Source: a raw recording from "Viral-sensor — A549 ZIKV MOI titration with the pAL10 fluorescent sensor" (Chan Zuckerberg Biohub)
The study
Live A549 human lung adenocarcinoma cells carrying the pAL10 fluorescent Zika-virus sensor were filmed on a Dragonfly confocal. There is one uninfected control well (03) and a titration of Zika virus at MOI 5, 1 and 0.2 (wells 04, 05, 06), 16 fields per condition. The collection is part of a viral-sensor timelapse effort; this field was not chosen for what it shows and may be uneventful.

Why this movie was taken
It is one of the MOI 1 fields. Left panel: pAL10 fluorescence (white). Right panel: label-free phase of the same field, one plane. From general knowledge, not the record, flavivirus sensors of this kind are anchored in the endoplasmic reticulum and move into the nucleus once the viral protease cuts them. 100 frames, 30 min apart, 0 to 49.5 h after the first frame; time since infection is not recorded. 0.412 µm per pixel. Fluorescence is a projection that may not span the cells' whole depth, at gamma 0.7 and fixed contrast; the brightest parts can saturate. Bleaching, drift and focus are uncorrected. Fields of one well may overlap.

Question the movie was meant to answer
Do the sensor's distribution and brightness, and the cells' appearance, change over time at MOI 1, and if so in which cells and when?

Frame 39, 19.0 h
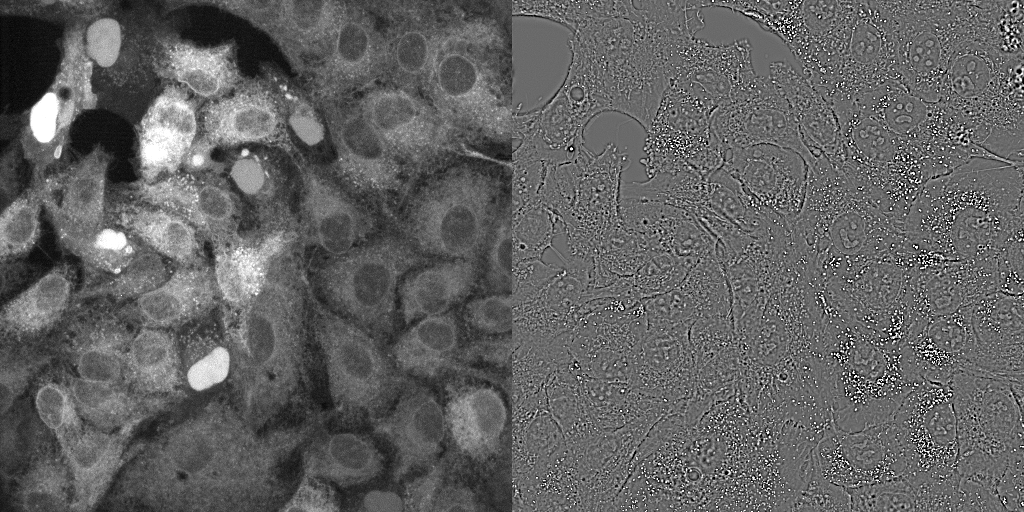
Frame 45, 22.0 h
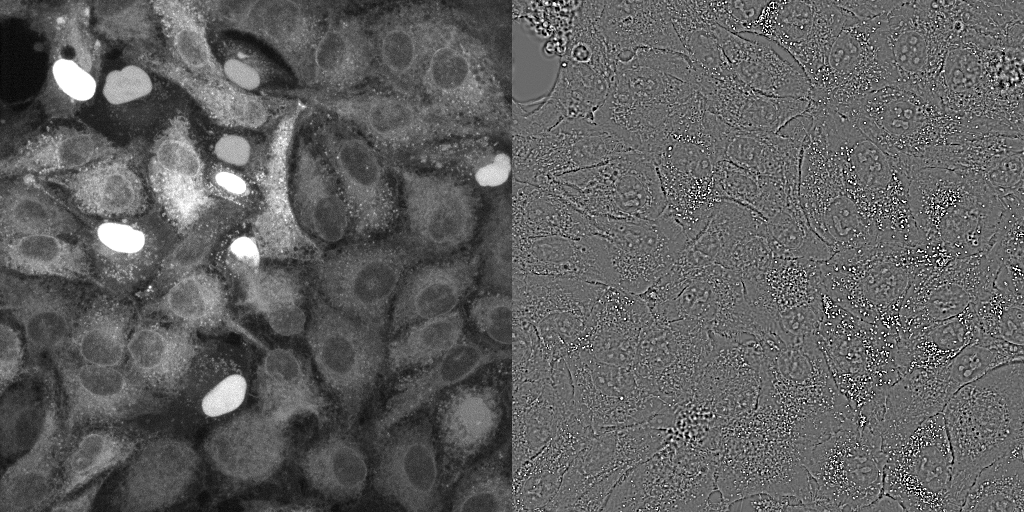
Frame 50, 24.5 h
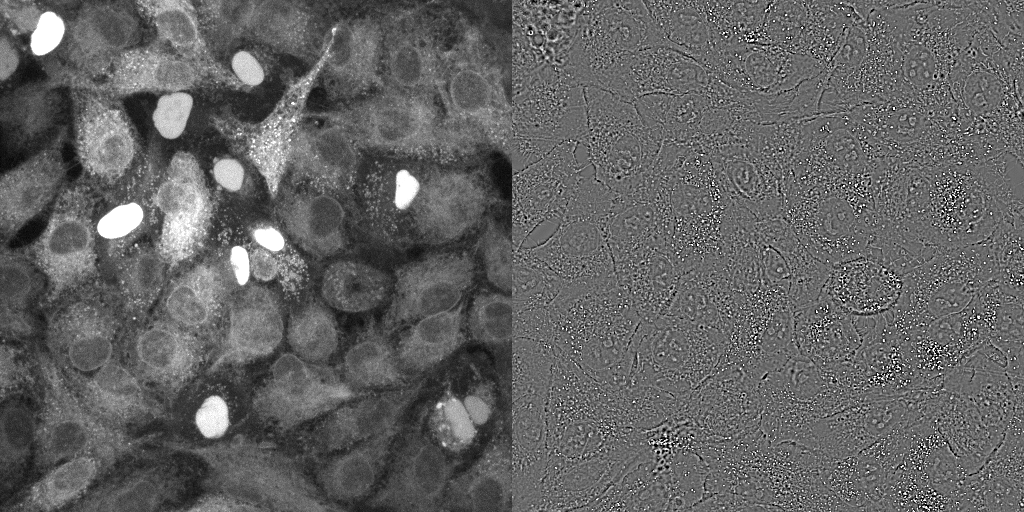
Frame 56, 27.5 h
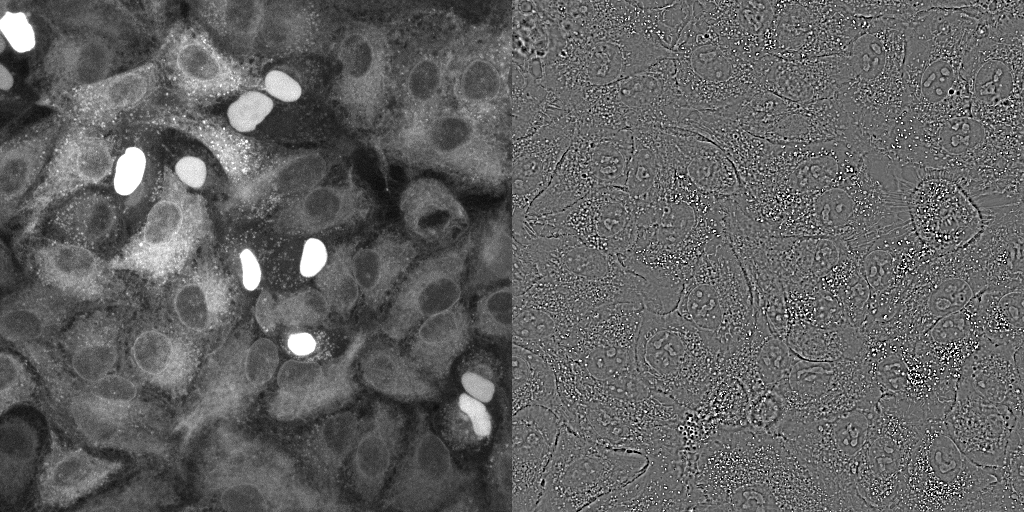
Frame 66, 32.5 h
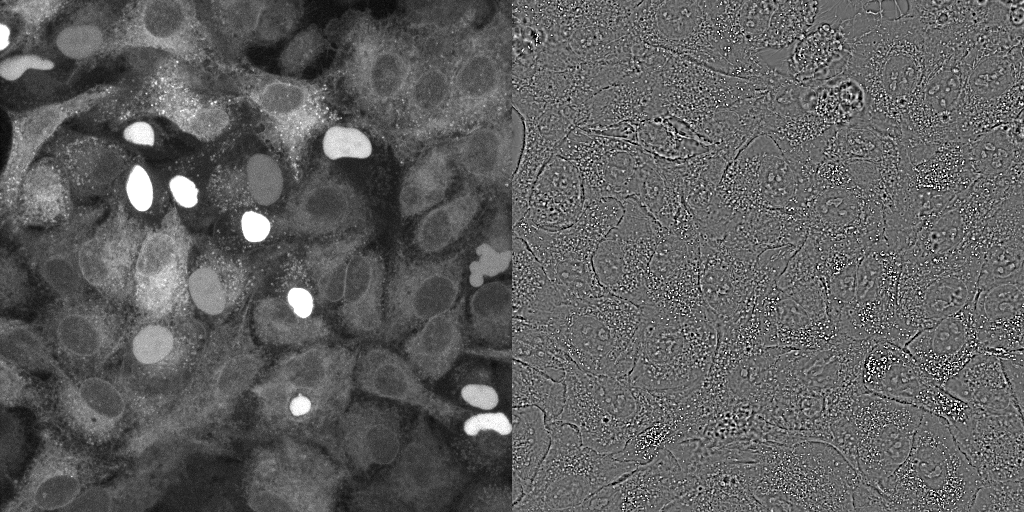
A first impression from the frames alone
Mitotic cells show their cleavage state: a clear chromosome shadow when uncleaved, even filling when cleaved. At 37.5 h two neighbours are in or entering mitosis in the same frame. The uncleaved bright cell has a sharp sensor-free rosette. The formerly nucleus-filled cell is an even oval with a few puncta and no comparable shadow. The central responder at 18 h also fills evenly, and the lower elongated responder did at about 25.5 h. ER membrane is normally kept out of the chromosome region, whereas a soluble released fragment could enter it. Mitosis would then not have to be discarded as a confounder, because a shadow would mark intact ER-bound sensor and even filling would mark a released pool. The notes treat mitosis mainly as something that blurs the readout.

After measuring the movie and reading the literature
Released sensor fills dividing cells; shadow test fails
In five cells whose nuclei had already filled with virus sensor, the sensor spread almost evenly as they dispersed for division, but the only one clearly caught with its chromosomes in view did show a shadow, and three of four dividing cells with intact sensor that were picked without looking for a shadow had little or none, so a single picture does not tell the two states apart.

The tests this claim needs most could not be run: no DNA dye, no z-stack, no uncut control, and no blind scoring of all mitoses. The nearest available test went against it as a readout. Of four unfilled dividing or rounded cells picked without regard to a shadow, one has a clear shadow (0.56) and three have little or none: 0.79 in the main movie, and 0.65-0.82 and 0.85 in two uninfected cells, where no viral cutting can occur. Five filled cells differ from these four only under some measuring settings (p 0.016 to 0.163).

What is seen is this. In five of five cells with a strongly filled nucleus, in three MOI 1 fields of one well, the nuclear sensor becomes cell-wide and nearly even (q 0.84-1.00, with one later frame at 0.73). Two of the five were followed to two daughters with refilled nuclei, a third probably so. Two were not seen to finish normally. The central and lower responders are even as reported. The second-group responder is even at f75, but at f76 has a chromosome-shaped dark patch, 0.136 against 0.186 around it and below all 24 surrounding discs. It was the only one of five clearly caught with compact chromosomes. Its bright unfilled neighbour in that frame is deeper, at 0.33. Sixteen unfilled cells collected because they had shadows span 0.20-0.58, but that comparison is circular. A partly filled cell (N/C up to 1.40) keeps a clear shadow, 0.67, and then makes daughters with filled nuclei, so a shadow does not exclude release.

The projection and sampling could have produced much of the contrast. Rounded cells rise out of a projection that may not span them, 30-min sampling catches different stages, and random positions already give a median of 0.79. Saturation could not, since dispersed cells are far below it.

The likely cause is ordinary: ER is kept out of the spindle region (PMC9066052), while a soluble nuclear fragment spreads at envelope breakdown and is imported again afterwards. Cutting, solubility and ER anchoring are inferred, not tested. Chromatin can also exclude soluble or nuclear proteins (PMC2737149), so a shadow need not mean ER.

The record says nothing of this. The nearest paper, a Zika sensor in A549 cells, suggests studying mitosis but the passages read do not describe this (PMC5850402). What is left is a small description: in these fields a filled nucleus can vanish in division and return in the daughters, so its loss alone should not be scored as reversal or death.

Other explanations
(1) Stage and focal-plane sampling makes the difference. For: filled cell even at f75, shadowed at f76; 3 of 4 unfilled cells not chosen by shadow have q 0.65 or higher; lower responder leaves the projection. Against: at f76 two mitotic cells in one frame differ, 0.84 v 0.33, though their stage and height need not match. Certainly contributes; enough alone about 30%.
(2) Selection: the deep-shadow class was collected by its shadows. For: true of 16 of 20 unfilled cells. It inflates the contrast with certainty; it does not explain the f76 pair, which the first reader also chose by eye.
(3) Rupture or death rather than mitosis. For: nuclei lost at main f92-95 break into globules; no two normal daughters seen for the lower responder or the 003002 cell. Against: 2 cells give two refilling daughters. In one or two cells about 25%; in all <3%.
(4) Fragment binds chromosomes and masks the shadow. Against: the one filled cell with a compact mass shows loss there, not enrichment. About 5%.
(5) Saturation. Against: dispersed cells are far below it (linear reference 0.16-0.43). <2%.

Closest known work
Nearest: PMC5850402 (opened, passages read): ER-tethered ZIKV-NLS-GFP released by NS2B-NS3 in live A549 cells; no nuclear translocation in mock; suggests using the reporter to study mitosis; the passages returned do not describe its distribution in dividing cells. PMC9640912 (opened, passages read): dengue reporter with an ER marker, nuclear reporter measured against ER signal; nothing on mitosis returned. PMC9066052 (opened, passages read): spindle lies in a membrane-free exclusion zone with ER packed outside; same rule as the deep shadow; no viral sensor. PMC2737149 (opened, passages read): GFP-NFAT5 is excluded from mitotic chromatin, so a shadow does not require ER anchoring; no virus. Dispersal and re-import of NLS cargo is established knowledge; searches 14 and 26 gave no single paper I read for it. Left as new: only the description of these events in a flavivirus sensor, in 5 filled and 1 partly filled cell.

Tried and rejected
'No shadow in the second-group responder' is rejected at f76. Phase ring detector to choose rounded cells blind to shadow: 268 to thousands of hits per movie, many apparently debris or texture; its q values (about 0.2-0.98) depend on uncertain centres and were not used as a rate. Uninfected round cells at its coordinates gave 0.70, 1.08 and 1.42 when re-measured, with centres not checked by eye; not counted. Tracks of bright nuclei that 'ended' were mostly motion, segmentation loss or death. Not run: blind scoring of every mitosis, matching of stage and plane (no DNA dye, no z-stack, 30 min apart), inhibitor or uncleavable control, any well-04 movie (none listed). Checks returned no pictures, so the planned close look at the uninfected cell and late frames of two fields were not seen.

